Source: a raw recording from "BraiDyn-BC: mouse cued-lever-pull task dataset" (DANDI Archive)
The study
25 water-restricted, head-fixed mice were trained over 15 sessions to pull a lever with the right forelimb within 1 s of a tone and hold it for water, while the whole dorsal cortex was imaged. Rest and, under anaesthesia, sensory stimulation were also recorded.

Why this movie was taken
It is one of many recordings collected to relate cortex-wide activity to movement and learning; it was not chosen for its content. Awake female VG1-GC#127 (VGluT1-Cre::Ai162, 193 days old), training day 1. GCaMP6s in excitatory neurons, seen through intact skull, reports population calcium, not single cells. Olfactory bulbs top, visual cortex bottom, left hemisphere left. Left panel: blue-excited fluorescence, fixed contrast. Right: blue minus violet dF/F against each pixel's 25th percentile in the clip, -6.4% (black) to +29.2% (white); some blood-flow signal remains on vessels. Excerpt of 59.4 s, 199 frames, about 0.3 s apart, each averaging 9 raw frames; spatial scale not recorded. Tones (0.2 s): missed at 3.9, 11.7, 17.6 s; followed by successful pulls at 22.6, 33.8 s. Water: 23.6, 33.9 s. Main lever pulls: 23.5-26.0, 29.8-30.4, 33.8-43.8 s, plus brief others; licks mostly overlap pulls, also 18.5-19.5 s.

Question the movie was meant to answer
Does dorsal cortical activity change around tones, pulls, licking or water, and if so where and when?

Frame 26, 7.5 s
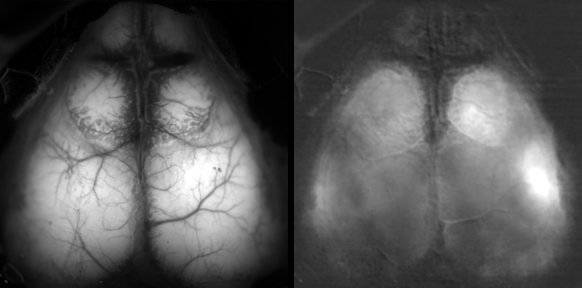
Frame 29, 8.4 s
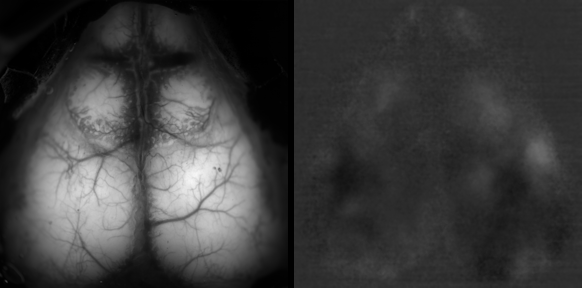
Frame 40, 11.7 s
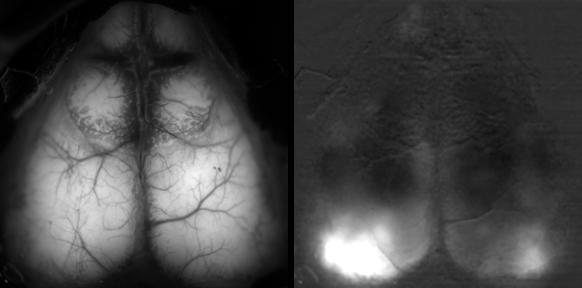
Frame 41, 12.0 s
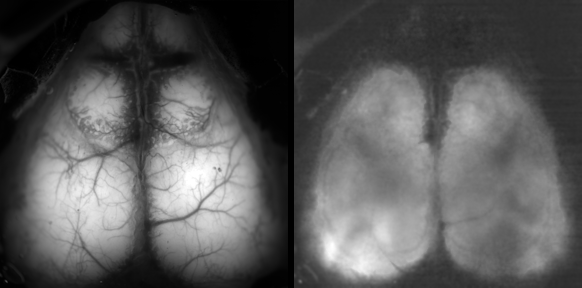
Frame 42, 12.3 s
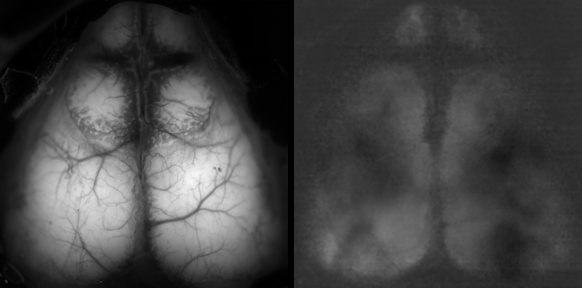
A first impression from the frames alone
Strongly one-sided ignition of left visual cortex during stillness, at the time of a missed tone. Seen: left visual cortex goes from below baseline to beyond the display range within one 0.3 s step. Only a small focus appears on the right, and sensorimotor cortex stays low. No pull or lick is recorded and the load sensor is near its minimum. Almost every other large activation in the clip is bilateral and tied to movement. Inference: a right-eye visual input, an orienting response or a spontaneous event that started locally. The tone coincides but frame averaging hides the order, and the 3.9 s tone gave nothing similar.

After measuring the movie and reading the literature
Left visual cortex fires first, whole cortex follows
In a quiet mouse the left visual cortex brightened abruptly and far more than the right, and in the next 0.3 s frame the whole top of the cortex lit up; the same two-step pattern was seen once in this mouse at rest without a tone, so a tone is not required, but what triggers it is untested.

The cause of this event could not be tested: eye and face video, 30 Hz frames and the mouse's visual map were not available. What is seen is clear. In frame 40 left visual cortex rises from -2.3 to 27.5%; the mirror region reaches 9.2%, and limb and frontal cortex do not move. The left-right difference is almost twice the largest one elsewhere in the clip. The unclipped blue panel shows the same step and the background is flat. Time averaging blurs order within 0.3 s but cannot create a one-sided step. The first reader stopped one frame early: in frame 41 dorsal cortex on both sides rises to about 10-13%, then darkens, and right visual cortex is briefly the brighter one.

A 0.2-pixel jump in frame 40 looked like a twitch, but bright posterior cortex biases rigid registration, and the predicted bias matches the measured shifts in all six movies. Lever, lick and load sensors show a quiet animal; eyes and whiskers are unknown.

The event recurs. The same mouse at rest, without tones, shows a similar map and global successor (r = 0.92, 0.83), and again on day 7 just after a tone (r = 0.89, 0.87). Bilateral events reach r = 0.77-0.84, so the maps alone are not very specific. A second mouse has two such sequences without a tone. Above 9%, 5 of 6 left-dominant visual-first steps were followed by a cortex-wide rise, against 0 of 22 others. Several things weaken this: the criteria were chosen after looking; all five come from two of four mice; at 5% it is 7 of 14 against 1 of 60; the rank correlation at 9% is not significant; and two of the five overlap licks or pulls.

The tone is not necessary, since the rest clip has none, and the other four tones in this clip gave no such step. It may sometimes trigger: 2 of this mouse's 8 tones coincide with a left-led step and a third with a nearly bilateral one (shift test p = 0.0015, post hoc, two events). Small eye, whisker and body movements occur spontaneously and after sounds (PMC8747496, PMC13326863), and saccades or twitches can drive V1 (PMC9534749, PMC9905016). I favour an orienting or arousal event with an unrecorded eye or face movement, about 50%, inferred. Right-field visual input, a purely sound-evoked response and spontaneous ignition remain open.

The passages read in the source paper do not report it. The nearest opened paper, PMC6510533, describes one-sided V1 activity against bilateral fluctuations; the left-led-then-global order was not found in my searches.

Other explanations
1. External input to the right visual field (light leak, moving object) followed by arousal: about 18%. For: left visual cortex plus a smaller lateral focus on the right fits a right-field stimulus reaching the vertical meridian (established retinotopy; not registered to this mouse's map). Against: no visual stimulus in the task; eyes shielded from excitation light. Room light not excluded.
2. Sound-evoked response through arousal or movement as the sole cause: about 17%. For: 3 of 8 tones in this mouse's two task clips have a visual step above 9% at the tone; sounds evoke small movements that explain V1 activity (PMC9905016). Against: the other four tones in the main clip gave no such step (the 17.6 s tone was followed by a slower, right-biased rise overlapping licking), one of the three is nearly bilateral, and the rest clip has no tones. Uncontrolled noise at rest is possible.
3. Spontaneous local ignition, including an interictal-like discharge in a GCaMP transgenic: about 13%. For: abrupt, large, quiet animal. Against: fall time resembles ordinary visual events here. Not excluded.
4. Artefact (blood flow, light, movement, registration, display): about 2%. Against: blue panel shows the same step, background flat, 0.2 px relief explained by registration bias.

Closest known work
Nearest: PMC6510533 (passages opened): ongoing widefield activity is mainly bilateral, less so in monocular V1; unilateral visual responses coexist with large bilateral fluctuations. Same: one-sided V1 against bilateral activity, same method. Differs: unilateral responses were to screen stimuli. Left as new, if it holds: a one-sided visual step without a programmed stimulus that precedes a cortex-wide rise.
PMC9905016 (passages opened): sound-evoked V1 activity explained by small movements. Differs: Neuropixels, stereotyped across trials.
PMC9534749 (passages opened): saccades drive V1, also without vision. Candidate mechanism; no cortex-wide imaging in the passages read.
PMC8747496 (passages opened): sounds evoke saccades rarely (3.5% against 1.3% in 100 ms). Would allow occasional tone-linked events.
PMC13326863 (passages opened): spontaneous and tone-triggered twitches with pupil dilation; recorded in auditory cortex.
PMC5550430 (listing only, not opened): induced V1 seizures and interictal events; described as far larger than normal visual responses.

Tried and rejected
Body twitch from frame-40 image displacement: rejected, registration bias predicts it. Display clipping as the cause: rejected with the unclipped blue panel. Violet/blood-flow origin: about 1 point only, inferred. Fast decay as a sign of artefact: rejected, other visual events fall as fast. Tone as necessary cause: rejected by the rest clip. Left-led events in every mouse: not supported, none in GC#51 or GC#85 at 9%. A graded link between asymmetry and the next global rise: not significant at 9% (p = 0.11; p = 0.24 without main), weak at 5% (rho 0.32). Not runnable: eye/face video, 30 Hz timing against the tone, visual-map registration, all missed tones.

